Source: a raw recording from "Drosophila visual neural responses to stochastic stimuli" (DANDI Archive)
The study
The authors image neurons of the motion-detection circuit in the optic lobe of living fruit flies by two-photon microscopy while the flies view visual stimuli. They alter ion channel expression in single cell types to ask how the timing of excitatory and inhibitory inputs to the direction-selective T4 and T5 cells bears on speed tuning.

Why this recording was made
It is one of many in the collection, and was not chosen for what it shows. It is a control female (Tm3_ArcLD, no manipulation listed); other recordings include flies with RNAi against the calcium channel cacophony in Tm3. Tm3 neurons, excitatory medulla inputs to T4, carry the voltage indicator ArcLight, which dims slightly on depolarisation. One panel shows fluorescence in grey (excitation 930 nm). The clip is raw frames 3781-4560 of 10060, 4 averaged per frame: 195 frames, 0 to 59.69 s at the stated 13 Hz (a series header says 3 Hz, taken to be an error). Frames appear already motion-corrected, which can leave black margins and jumps. They are smoothed by 1 px, with fixed contrast, gamma 0.8, enlarged 2x; bleaching is not corrected. The scale, orientation and the stimulus during this clip are not recorded. Stripes or uniform flicker are probably stray stimulus light; voltage signals may be too small to see.

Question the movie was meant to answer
Does ArcLight fluorescence in Tm3 neurons change during a visual-stimulus session, and if so, where and when?

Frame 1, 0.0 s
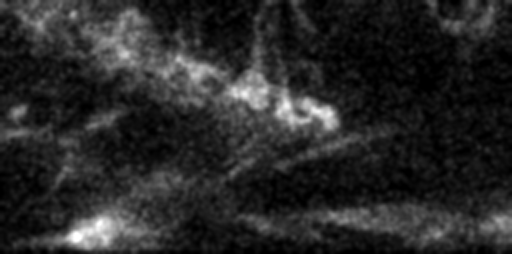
Tm3 neurons carry brightness-increase signals through the fly's ON motion pathway. In other work, light hyperpolarises L1, whose glutamate inhibits Tm3, so reduced release lets Tm3 depolarise. That step is shared: ON responses survive loss of the glutamate receptor GluClα from single cell types, and GABA receptors contribute (PMC6845231). Tm3's cholinergic output excites the middle of T4 dendrites in medulla layer 10, between glutamatergic and GABAergic inputs (PMC8891015), and T4 compares their timing to compute direction. Cacophony, the main presynaptic calcium channel, supports transmitter release and may also shape the voltage response. Tm3 is unmanipulated in this fly, so its signal sets the baseline for knockdown flies. ArcLight dims by 30-40% for a 100 mV depolarisation in cultured cells (PMC4242678), so a 10 mV ON response should darken Tm3 by only a few percent.

Here the Tm3 processes form an oblique band of lumpy arbors, with thin neurites joining two of its swellings from one side. This resembles axons entering a layer of synaptic boutons, probably proximal medulla, though the layer cannot be confirmed without orientation. Other labelled neurites and a second band may belong to another layer or the lobula. ArcLight sits in membrane, so brighter spots probably mean denser or better-focused membrane rather than stronger activity. One frame gives resting structure only; whether Tm3 is responding must come from changes over time.

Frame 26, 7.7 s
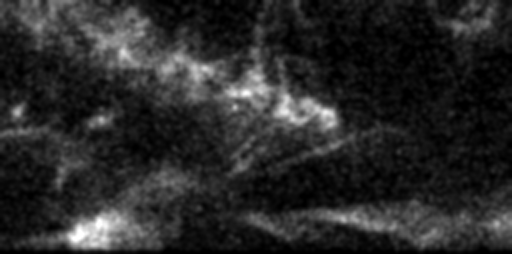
The Tm3 neurons show no clear voltage response in this interval. The lumpy band of arbors keeps its brightness within the 3-4% flicker between neighbouring frames. The clearest changes are two very brief movements of the brain, each confined to one averaged frame. At 3.1 s the short neurite beneath the band nearly vanishes while the long one beside it stays visible; at 5.2 s both almost disappear and the arbors blur. The neurites return along nearly the same paths within about 0.3 s each time. Depolarisation would dim ArcLight in place, leaving each process with its shape, whereas here processes drop out and come back, as expected if tissue shifts through the thin optical section. Losing one neurite but not its neighbour suits different depths. Muscle contraction or haemolymph pumping could move the brain this way, and sideways motion correction cannot undo it.

This does not mean Tm3 is silent. Its graded ON responses should change ArcLight by only a few percent, and averaging over about 0.3 s could hide brief ones. Any dimming that coincides with such a shift should not be read as depolarisation.

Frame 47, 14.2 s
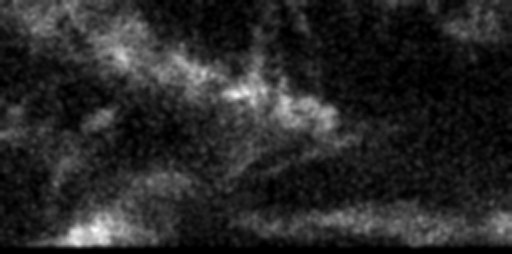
The Tm3 arbors again show no change that can be assigned to voltage, and brain movement remains the better explanation. The terminal swelling at the free end of the band is the one place that looks like a response: it stays bright to 13.5 s, then loses about a fifth of its fluorescence by 13.8 s and stays dimmer at 14.2 s, while the neighbouring arbor keeps its bright core. A local dimming could in principle be depolarisation of Tm3 in one or two columns. The swelling still shows its ring-like outline at 14.2 s, so shape alone does not exclude this. But the whole field softens in the same frames: the thin neurites beneath the band fade from 13.5 s and the second band loses its sharp edge. Depolarisation would not blur membranes across separate layers, and a fifth is several times the loss expected from a graded response.

The long neurite had already faded briefly at 11.1 and 12.6 s, returning within about 0.3 s each time, so the tissue probably moves in and out of the optical section repeatedly. Unequal loss along the band would fit a slight tilt or different arbor depths. Recovery of brightness together with shape would support this; dimming in place, with shape kept, would favour a voltage response.

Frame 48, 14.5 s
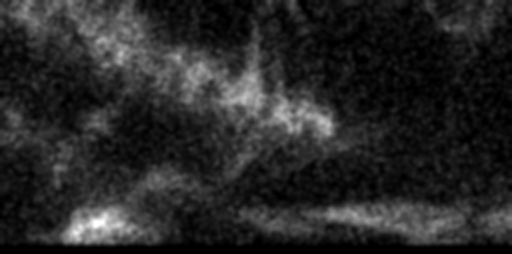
The Tm3 layer most likely moved through the optical section again, this time within about 0.3 s, which suits a brief muscle twitch or pumping movement better than slow drift. This is the most abrupt change so far. Different labelled membranes gain and lose visibility together: the long thin neurite passing beneath the terminal swelling nearly vanishes, while a process joining the middle of the band from the opposite side sharpens and the second band brightens and regains a distinct edge. The neighbouring arbor's compact bright core spreads into a diffuse patch. The terminal swelling's ring breaks up, its lobes rearranging into an arch with a brighter outer edge, although its total fluorescence hardly changes.

Depolarisation of Tm3 could dim ArcLight, but it could not redraw arbors or reveal a neurite. The terminal has regained neither its earlier shape nor its earlier brightness, so the recovery test remains open. A small voltage change could be hidden beneath this movement.

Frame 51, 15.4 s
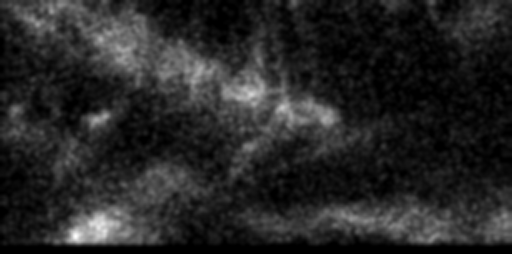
The Tm3 layer probably shifts back and forth through the optical section, so the jump at 14.5 s looks less like a single twitch and more like part of a repeated movement. At 14.8 s two thin processes entering the band stand out and the second band evens out. By 15.1 s those processes have faded and the second band has regained its wedge-shaped edge, much as at 14.5 s. At 15.4 s the view changes again: the terminal swelling closes into a ring-like outline, an isolated varicosity beside the band sharpens, and the second band blurs, its fluorescence spreading rather than falling. Pumping of haemolymph or repeated muscle contraction could do this, but four time points cannot establish a rhythm.

The terminal's ring returns while the swelling is dimmer still, about a quarter below its level over the first 12 s, so the recovery test is only half met. Shape came back without brightness, which could be taken for depolarisation. But the varicosity sharpens and the second band gains total fluorescence in the same frame, and Tm3 depolarisation would brighten neither, so a tilt or depth change remains the better reading. A small voltage change remains possible but unresolved.

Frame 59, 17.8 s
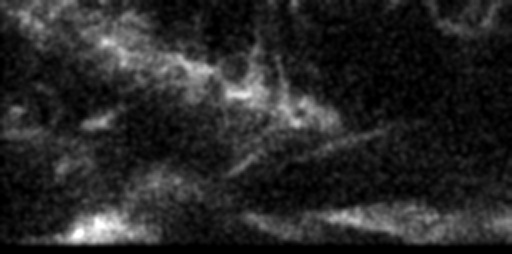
The Tm3 layer settles after the fast movements, but at a displaced depth rather than where it began. Blur comes and goes until 16.0 s; at 16.3 s the arbors sharpen, the neurites beneath them become thin lines, and the second band resolves into two tapered lobes. That arrangement mostly holds to 17.8 s, when the long neurite can be traced further past the terminal swelling and a curved outline far from the band sharpens, possibly membrane around a cell body. Neurite growth would not be this fast.

The terminal swelling does not regain its earlier brightness. It stays about a quarter dimmer than over the first 12 s, and its lobes are softer, whereas the middle arbor has lost only about 7% and the far band almost nothing. Sustained dimming is what depolarisation of Tm3 in one or two columns would give. However, the second band is about a fifth brighter and the isolated varicosity is also brighter and sharper, and the loss is several times that expected from a graded response. A tilt or depth shift that takes the section out of the terminal and further into the second band explains the opposite changes together. A voltage response of a few percent could still be hidden, and the stimulus is unknown.

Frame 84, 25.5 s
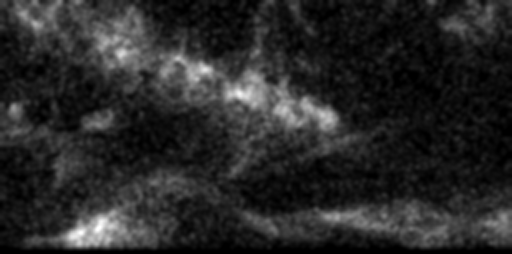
The Tm3 layer creeps slowly back toward its starting depth over this interval, interrupted by one brief excursion. At 19.1 s the neurites beneath the band nearly vanish and the arbors blur together for a single averaged frame; by 19.7 s the neurites are crisp again. The slower change is the larger one. From about 20 to 24 s the terminal swelling brightens by roughly a fifth and regains its lobes, while the second band dims by about a tenth and the varicosity slightly. The whole pattern of membranes comes to resemble the opening seconds more closely, then levels off before reaching them.

Brightness and structure return together at the terminal, which completes the recovery test in favour of movement: its dimming after the earlier jump came from where the section cut it. ArcLight would also brighten if Tm3 hyperpolarised, but voltage would not redraw the lobes or dim the second band in step. A return over several seconds suggests tissue relaxing elastically after being pushed or pulled, though the force is not visible.

By 25.5 s the neurites blur slightly again and one process entering from the opposite side has largely disappeared. The middle and far arbors stay within a few percent throughout, so no Tm3 voltage response stands out.

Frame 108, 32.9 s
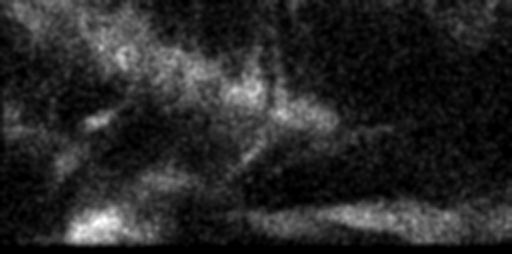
The Tm3 layer rests for several seconds with small interruptions, then shifts in depth abruptly at 32.9 s. Sharpness dips for one averaged frame at 26.5 s and for two around 30.2-30.5 s, when the second band blurs; the long neurite is also weak from 29.5 to 30.5 s, then recovers by about 31 s. In between, the long neurite below the terminal swelling and a process entering from the opposite side are clear, as at 28.0 s. The terminal loses about a tenth of its brightness between 27.7 and 30.5 s but keeps its lobes and is then steady to 32.6 s, while the varicosity and second band brighten slightly. Those opposite changes fit slow tissue drift better than Tm3 depolarisation.

Between 32.6 and 32.9 s, within one averaged frame, the terminal dims by about a sixth and its lobes merge into a haze, while the second band brightens by about a third and smooths. The long neurite almost vanishes while the shorter one next to it stays distinct, and a thin process appears between the isolated varicosity and the band. Such unequal changes suit a tilt or different depths of the processes. Bleaching should fade structures without redrawing them.

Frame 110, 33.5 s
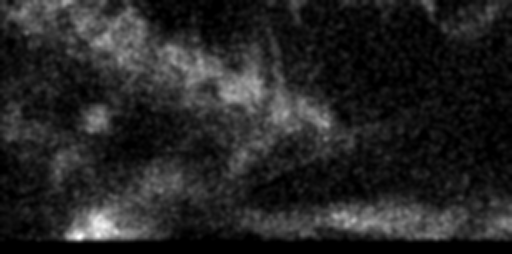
The Tm3 layer goes on moving after the step at 32.9 s, and the progressive change over about 0.6 s suggests tissue sliding through the optical section rather than a voltage response. The isolated varicosity shows this best: it has a tapered process pointing toward the band at 32.9 s, keeps only a short stub at 33.2 s, and is a rounded spot by 33.5 s. Its peak falls by about a fifth while its total fluorescence rises slightly, so the section probably leaves the connecting neurite and cuts a broader part of the swelling; retraction is unlikely this fast.

Other Tm3 membranes change unequally. The middle arbors dim by about a tenth at 33.2 s, as a shared depolarisation might cause, but they also blur: the ring-like bright spot in the arbor farthest from the terminal dissolves and the short neurite broadens. Meanwhile a process entering from the opposite side becomes a crisp thin line, the terminal regains a bright oblique edge, and the distant curved outline reappears. The second band loses its sharp outline but stays well above its brightness before the movement, so any depolarisation beneath these changes cannot be separated from them.

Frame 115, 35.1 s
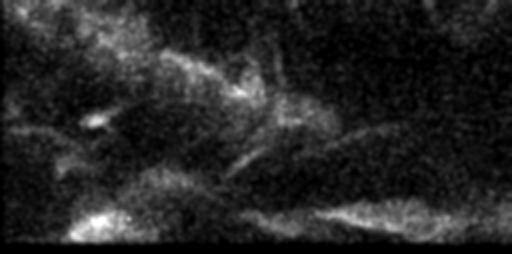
The Tm3 layer reaches its greatest displacement of the recording so far, then comes to rest there. Until 34.5 s the membranes stay blurred and the field slides sideways, furthest at about 33.8-34.2 s. Every part of the arbor band is dimmer than before the movement, the terminal swelling by about a fifth and the middle and far arbors by about a tenth. A band-wide dimming lasting over a second is what depolarisation of many Tm3 cells would look like. However, the second band and the isolated varicosity are about 15% brighter over the same frames, and the neurites lose contrast, so a depth shift explains it better. Rapid motion smeared by frame averaging may add to the blur.

By 35.1 s the membranes sharpen together. The second band resolves into two bright tapered lobes, the long neurite beyond the terminal reappears, the short neurite narrows to a crisp line, and a thin bright strand links the middle arbors. The isolated varicosity regains its tapered process, which supports sectioning over retraction. This plane resembles the displaced one at 16.3-17.8 s, not the opening: the terminal is at its dimmest, more than a third below its early level, while its neighbours have largely recovered. A different cut through that arbor is likelier than local depolarisation.

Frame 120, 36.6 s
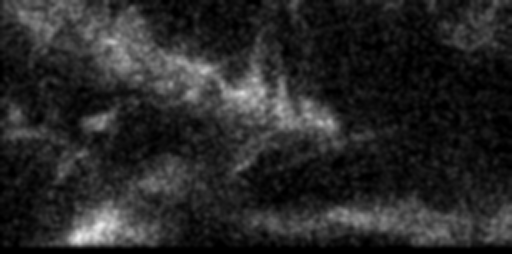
The Tm3 layer begins to creep back from its displaced depth, then is jolted by another very brief movement. From 35.1 to 36.3 s the long neurite, the short neurite and the second band's two tapered lobes keep their form, yet brightness shifts steadily: the terminal swelling gains about 15%, while the second band and the isolated varicosity each lose 10-15%. The varicosity roughly keeps its tapered shape, so on its own this could pass for local depolarisation dimming ArcLight in place. The matching loss in the second band, and the opposite gain at the terminal, fit better with tissue relaxing slowly through the optical section and undoing the earlier shift.

By 36.6 s, within one averaged frame, the long neurite is nearly lost, the lobes blur together and the distant curved outline fills into a hazy patch. The terminal brightens further and the varicosity drops, while a process at the terminal's base stands out. A brief muscle contraction shifting the tissue in depth would explain these linked changes. The middle and far arbors stay within a few percent, so no wider Tm3 voltage response appears.

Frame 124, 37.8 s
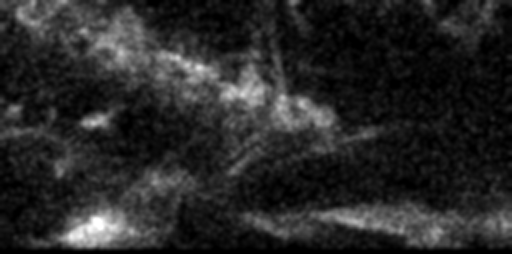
The Tm3 layer recovers from the jolt within about 0.3 s, so the jump at 36.6 s was a very brief excursion, as a muscle twitch would produce. By 36.9 s the long neurite and the second band's two tapered lobes have returned together, and the isolated varicosity regains brightness along with its taper. The tissue does not return to its opening position: it rejoins the slow recovery already under way, with the terminal swelling still about a quarter dimmer than over the first 12 s. A fast twitch riding on a slower relaxation would give both.

By 37.8 s the short neurite resolves into two parallel lines, probably neighbouring processes. The process at the base of the terminal swelling becomes a long, thin line, and a bright strand again runs along the middle arbor, as at 35.1 s. The terminal gains a little brightness and its edge gives way to rounded lobes, so its brightness shifts with its shape. No arbor shows a sustained dimming in place that could be assigned to Tm3 depolarisation.

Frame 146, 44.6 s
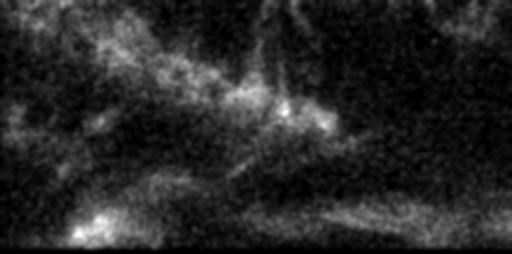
The Tm3 layer continues its slow relaxation for almost five seconds, then the brain jumps in depth again. Through 42.5 s the long neurite and the second band's two tapered lobes persist, while the short neurite's parallel lines merge and partly separate. The terminal swelling brightens by roughly a tenth as its lobes rearrange, moving toward its early level. The middle arbor keeps its bright core, so this calm stretch shows no sustained dimming that suggests Tm3 depolarisation.

The long neurite softens briefly at 42.8 and 43.4 s but is sharp again at 44.0 s. The real jump comes between 44.3 and 44.6 s: the neurite is nearly lost, the varicosity is dim and blurred, and the distant outline is hazy, while the terminal brightens by about 15%. The excursion at 36.6 s also brightened the terminal and dimmed the varicosity, but it dimmed the second band, which does not happen here, so the direction of displacement is only partly shared.

A compact bright spot appears where a process enters the terminal swelling. ArcLight would brighten if Tm3 hyperpolarised there, but with so much else redrawn, dense membrane at the entry point coming into the section is likelier.

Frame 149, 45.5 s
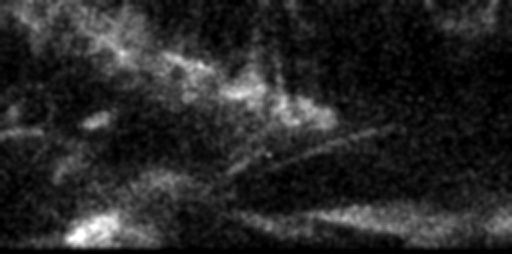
The Tm3 layer returns close to where it was before the jump, more gradually than after the excursion at 36.6 s, probably as muscle relaxes. It is still displaced at 44.9 s. By 45.2 s the long neurite is faintly traceable and the isolated varicosity more compact. By 45.5 s the neurite is a crisp line, the second band has its tapered lobes and the middle arbors regain their bright strand. The processes entering from the opposite side fade meanwhile, so they probably lie at a different depth from the long neurite.

That neurite runs beneath the terminal swelling and past it without visibly joining, so it may serve another column or layer.

The compact spot at the terminal's entry has already spread by 44.9 s, before the tissue returned, so it was too fleeting to suggest hyperpolarisation. The terminal's outer end dims by about a sixth as its lobes rearrange, which undoes the gain at the jump, so movement explains it and Tm3 depolarisation cannot be separated there.

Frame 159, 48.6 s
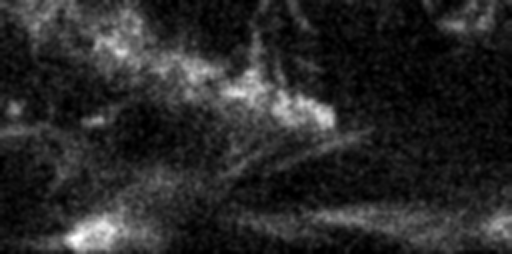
The Tm3 layer moves slowly back toward the depth it held in the opening seconds, while a smaller, faster movement continues on top, possibly haemolymph pumping or weak muscle contractions. The long neurite weakens slightly at 46.2 and 47.1 s and recovers in between, too few cycles to establish a rhythm. The slower trend is clearer: between 45.5 and 48.6 s the terminal swelling brightens by 15-20% as its lobes merge, while the second band dims by about a quarter and softens. The process entering the middle arbor from the opposite side strengthens and another beyond it becomes distinct. The long neurite is broader but still visible at 48.6 s, so its depth overlaps with those processes.

The isolated varicosity also dims over about two seconds, as local depolarisation might cause, but it narrows to a small streak, so the section probably catches less of it. Hyperpolarisation could raise ArcLight at the terminal. Yet the opening seconds combined a bright terminal with a dim varicosity and second band in the same way, so a return of the tissue explains all three, and the middle arbor's steady brightness gives no sign of a shared Tm3 response.

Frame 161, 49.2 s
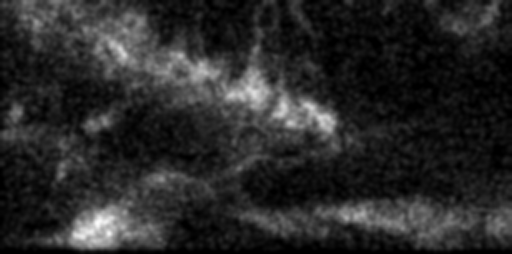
The Tm3 layer's slow drift gives way to a faster shift in depth, probably from a muscle contraction, with the section reaching a plane not clearly seen before. The long neurite shortens and fades by 48.9 s and is essentially gone at 49.2 s. In its place a curved thin process appears beneath the band and seems to continue into an arched one nearer the bright labelled mass. A neurite could not regrow along a new path in 0.3 s, so these are probably different stretches of membrane, or different neurites, brought into the section.

The isolated varicosity lengthens again at 48.9 s and then broadens, which supports sectioning over local depolarisation for its earlier narrowing and dimming. The terminal swelling stays bright while a darker gap opens between its lobes and a faint strand emerges below its outer end. That gap could mimic local depolarisation, but ArcLight dimming would not add a strand, so no Tm3 voltage response can be assigned here.

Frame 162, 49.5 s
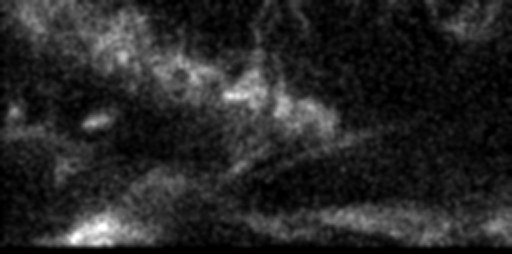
The Tm3 layer jumps to another depth within about 0.3 s, so the plane reached at 49.2 s was a brief excursion, probably part of a muscle twitch. The long neurite reappears, faint and broken, beneath the terminal swelling and again runs past it, while the curved process and the arch near the bright labelled mass lose their lines. A short oblique stretch where the curved process began is still visible, so part of that process may be the short neurite cut at another depth. The tissue does not go back to where it was at 48.6 s: the second band has soft edges, and the terminal is clearly dimmer than before the movement.

The terminal loses nearly a fifth of its fluorescence in this one step, mainly at its bright outer edge, while keeping its rough outline, as Tm3 depolarisation might cause. However, its inner lobes merge, the neighbouring arbor opens around a dark centre, and the isolated varicosity contracts to a compact oval with a brighter peak. A similar terminal loss accompanied the fast movements near 14 and 33 s. A changed section explains all of these together; a small voltage change beneath it remains possible.

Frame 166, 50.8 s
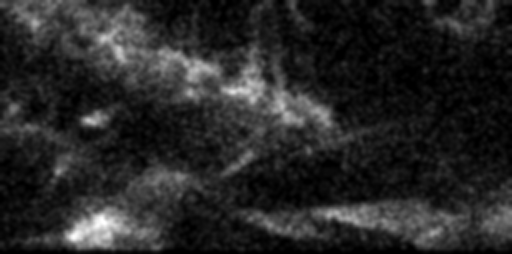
The Tm3 layer regains focus in small, uneven steps, but at a displaced depth, so it has settled rather than returned. The long neurite fades again at 49.8 s and is faintly traceable beyond the terminal swelling by 50.2 s, when the second band regains its two tapered lobes. These lobes sharpen and brighten through 50.8 s, while the long neurite stays faint. The terminal remains about a fifth dimmer than it was just before the movement. A bright second band with a dim terminal is the combination that followed the earlier large movements, which suggests the tissue tends to be pushed the same way, perhaps by the same muscles.

The short neurite extends up to the base of the terminal swelling at 50.2 s and resolves into parallel lines at 50.5 s, so these neighbouring processes, rather than the long neurite, may supply that arbor. By 50.8 s only their far stretch remains in the section.

The middle arbor's bright strand gathers into a clump, then returns in nearly its original shape and brightness, which favours movement over a voltage change. The terminal dims further between its lobes by 50.8 s, but they have rearranged, so this cannot be assigned to Tm3 depolarisation.

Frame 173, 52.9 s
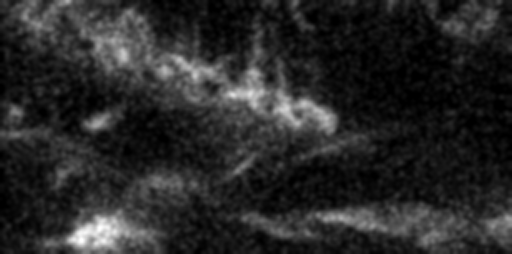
The Tm3 layer relaxes slowly from its displaced depth over about two seconds, with small residual shifts on top, probably weak muscle or haemolymph movement. The terminal swelling brightens by roughly a tenth while the second band dims a little, the same opposite trend that followed the earlier large movements. The long neurite, still faint at 50.8 s, is a clear line by 51.4 s and again at 52.6 s, while the second band keeps its two tapered lobes.

The short neurite's parallel lines repeatedly reach toward the base of the terminal swelling, supporting the idea that these processes supply it, though after a small jump at 52.9 s only the far stretch remains. The distant curved outline closes into a ring-like arc at 52.3 s, then fills in by 52.9 s, as expected if the section moves from a cell body's middle to its surface.

This steadier stretch again tests voltage. The bright strand in the middle arbor only flickers in place, without lasting dimming. The terminal's lobes open and close around a dark gap and end as an arch with a brighter edge. That rearrangement favours movement, so no Tm3 depolarisation can be assigned.

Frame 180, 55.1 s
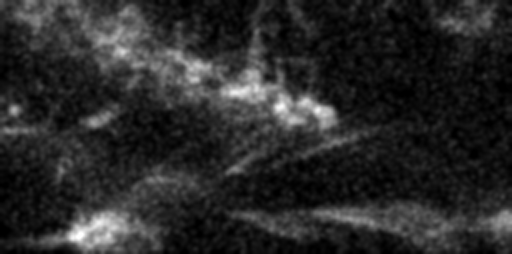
The Tm3 layer continues to relax toward its opening depth, without any large jump after 52.9 s. The terminal swelling brightens by about a tenth to its level of the first ten seconds, while the second band dims slightly. The second band keeps its two tapered lobes, and the long neurite persists throughout, sharpest at 55.1 s.

At 54.2-54.5 s the long neurite can be followed back toward the far end of the short neurite, whose parallel lines show again. These processes may therefore run in one tract before diverging to different columns or layers, though crossing at slightly different depths would look similar.

The terminal swelling's arch breaks into compact bright clumps by 55.1 s, probably separate boutons or folds of arbor membrane. Hyperpolarisation could brighten ArcLight, but the redrawn outline and the opposite change in the second band favour a different cut. The middle arbor's bright strand flickers by a few percent without lasting dimming, so no sustained Tm3 depolarisation is visible.

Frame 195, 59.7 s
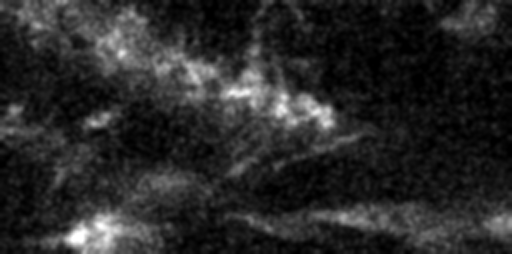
The Tm3 layer makes one more brief excursion, then settles near its opening depth. At 56.6 s both neurites beneath the band blur, the second band's lobes soften and lose over a tenth of their brightness, and the terminal swelling dims slightly. The long neurite is clear again by 56.9 s and the short one by 57.2 s, as a muscle twitch would allow, while the second band takes another second or so to recover.

At 56.0 s a process from the opposite side runs straight into the terminal swelling's inner lobe. In other work, Tm3 axons cross the medulla, arborise and continue to the lobula, so this process and the parallel neurites beneath could be the two ends of such axons, although their continuity is not shown.

From 57.8 s the middle arbor and the terminal vary by a few percent, no more than the flicker between neighbouring frames, and the terminal ends within about 5% of its early brightness. Across this minute, no Tm3 voltage response can be separated from movement: large dimmings follow displacements of the tissue, and responses of a few percent are hidden in noise. Separating those would need stimulus-aligned averaging.

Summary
In other work, Tm3 neurons depolarise to brightness increases and excite T4 dendrites, supplying one of the timed inputs from which T4 computes motion direction. ArcLight dims by 30-40% per 100 mV in cultured cells (PMC4242678), so Tm3 responses should darken it by only a few percent. Over this minute, the labelled arbors, neurites and second band kept their basic architecture, and most visible change came from the brain probably moving through the thin optical section. Two kinds of movement stand out. Brief excursions blur or remove neurites for one averaged frame or a few (3.1, 5.2, 19.1, 26.5, 30.2-30.5, 36.6, 44.6-45.2 and 56.6 s). Three larger movements (13.8-16.0, 32.9-34.8 and 48.9-50.2 s) leave the tissue displaced, after which it creeps back over about 5-13 s, in part or nearly fully. By 59.7 s the arbors and neurites resembled those at 0.0 s, and the band had lost only a few percent, so lasting structural change or strong bleaching is unlikely.

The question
The movie answers only partly: ArcLight fluorescence changes locally, but no change can be assigned to Tm3 voltage. The terminal swelling changes most. Compared with the first 12 s it is dimmer by about a quarter at 16.3-18.5 s, over a third at 35.1-35.7 s and a fifth at 49.5-50.8 s, recovering slowly each time. These sustained dimmings look like depolarisation, but the second band and isolated varicosity brighten together in each case, neurites change visibility, and the losses are larger than graded responses should give. Depth or tilt explains them better. At 33.2-34.5 s all arbors of the band dim together by 10-20%, again while the second band brightens. The middle and far arbors otherwise stay within a few percent. Outside the blurred frames, a shared dimming of 5% lasting a second would probably have stood out from the noise; one of 2% would not. The largest shared dip, about 4% at 3.4-4.0 s, directly follows a movement. Small or brief responses therefore remain possible, since the stimulus timing is unknown and frames are averaged.

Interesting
1. The tissue is displaced quickly and returns slowly, with the terminal dim and the second band bright after each of the three large movements (16.3, 35.1, 50.2 s). Muscle contraction followed by elastic relaxation could do this. I am fairly confident of depth or tilt movement, but not of its cause. Fast volumetric imaging of a voltage-insensitive membrane marker, with leg, proboscis and heart monitoring, would test it.

2. Parallel neurites beneath the band approach the terminal swelling (50.5-52.9 s), and another process enters its inner lobe from the opposite side (56.0 s). They could be two ends of Tm3 axons crossing this layer. Other control recordings show a compact bright layer and a broader, dimmer one with fine parallel neurites between them, which fits proximal and distal Tm3 arbors. Confidence is low to moderate, because continuity is not shown. Sparse single-cell labelling and a z-stack, compared with connectome reconstructions, would test it.

3. The terminal swelling appears as a ring, arch or clumps at different times, with dark gaps inside. ArcLight membrane may surround unlabelled cytoplasm or neighbouring neurites. I am moderately confident of a hollow or lobed arbor, but unsure what fills it. Co-labelling Tm3 cytoplasm and presynaptic sites, with high-resolution or expansion microscopy, would distinguish these.

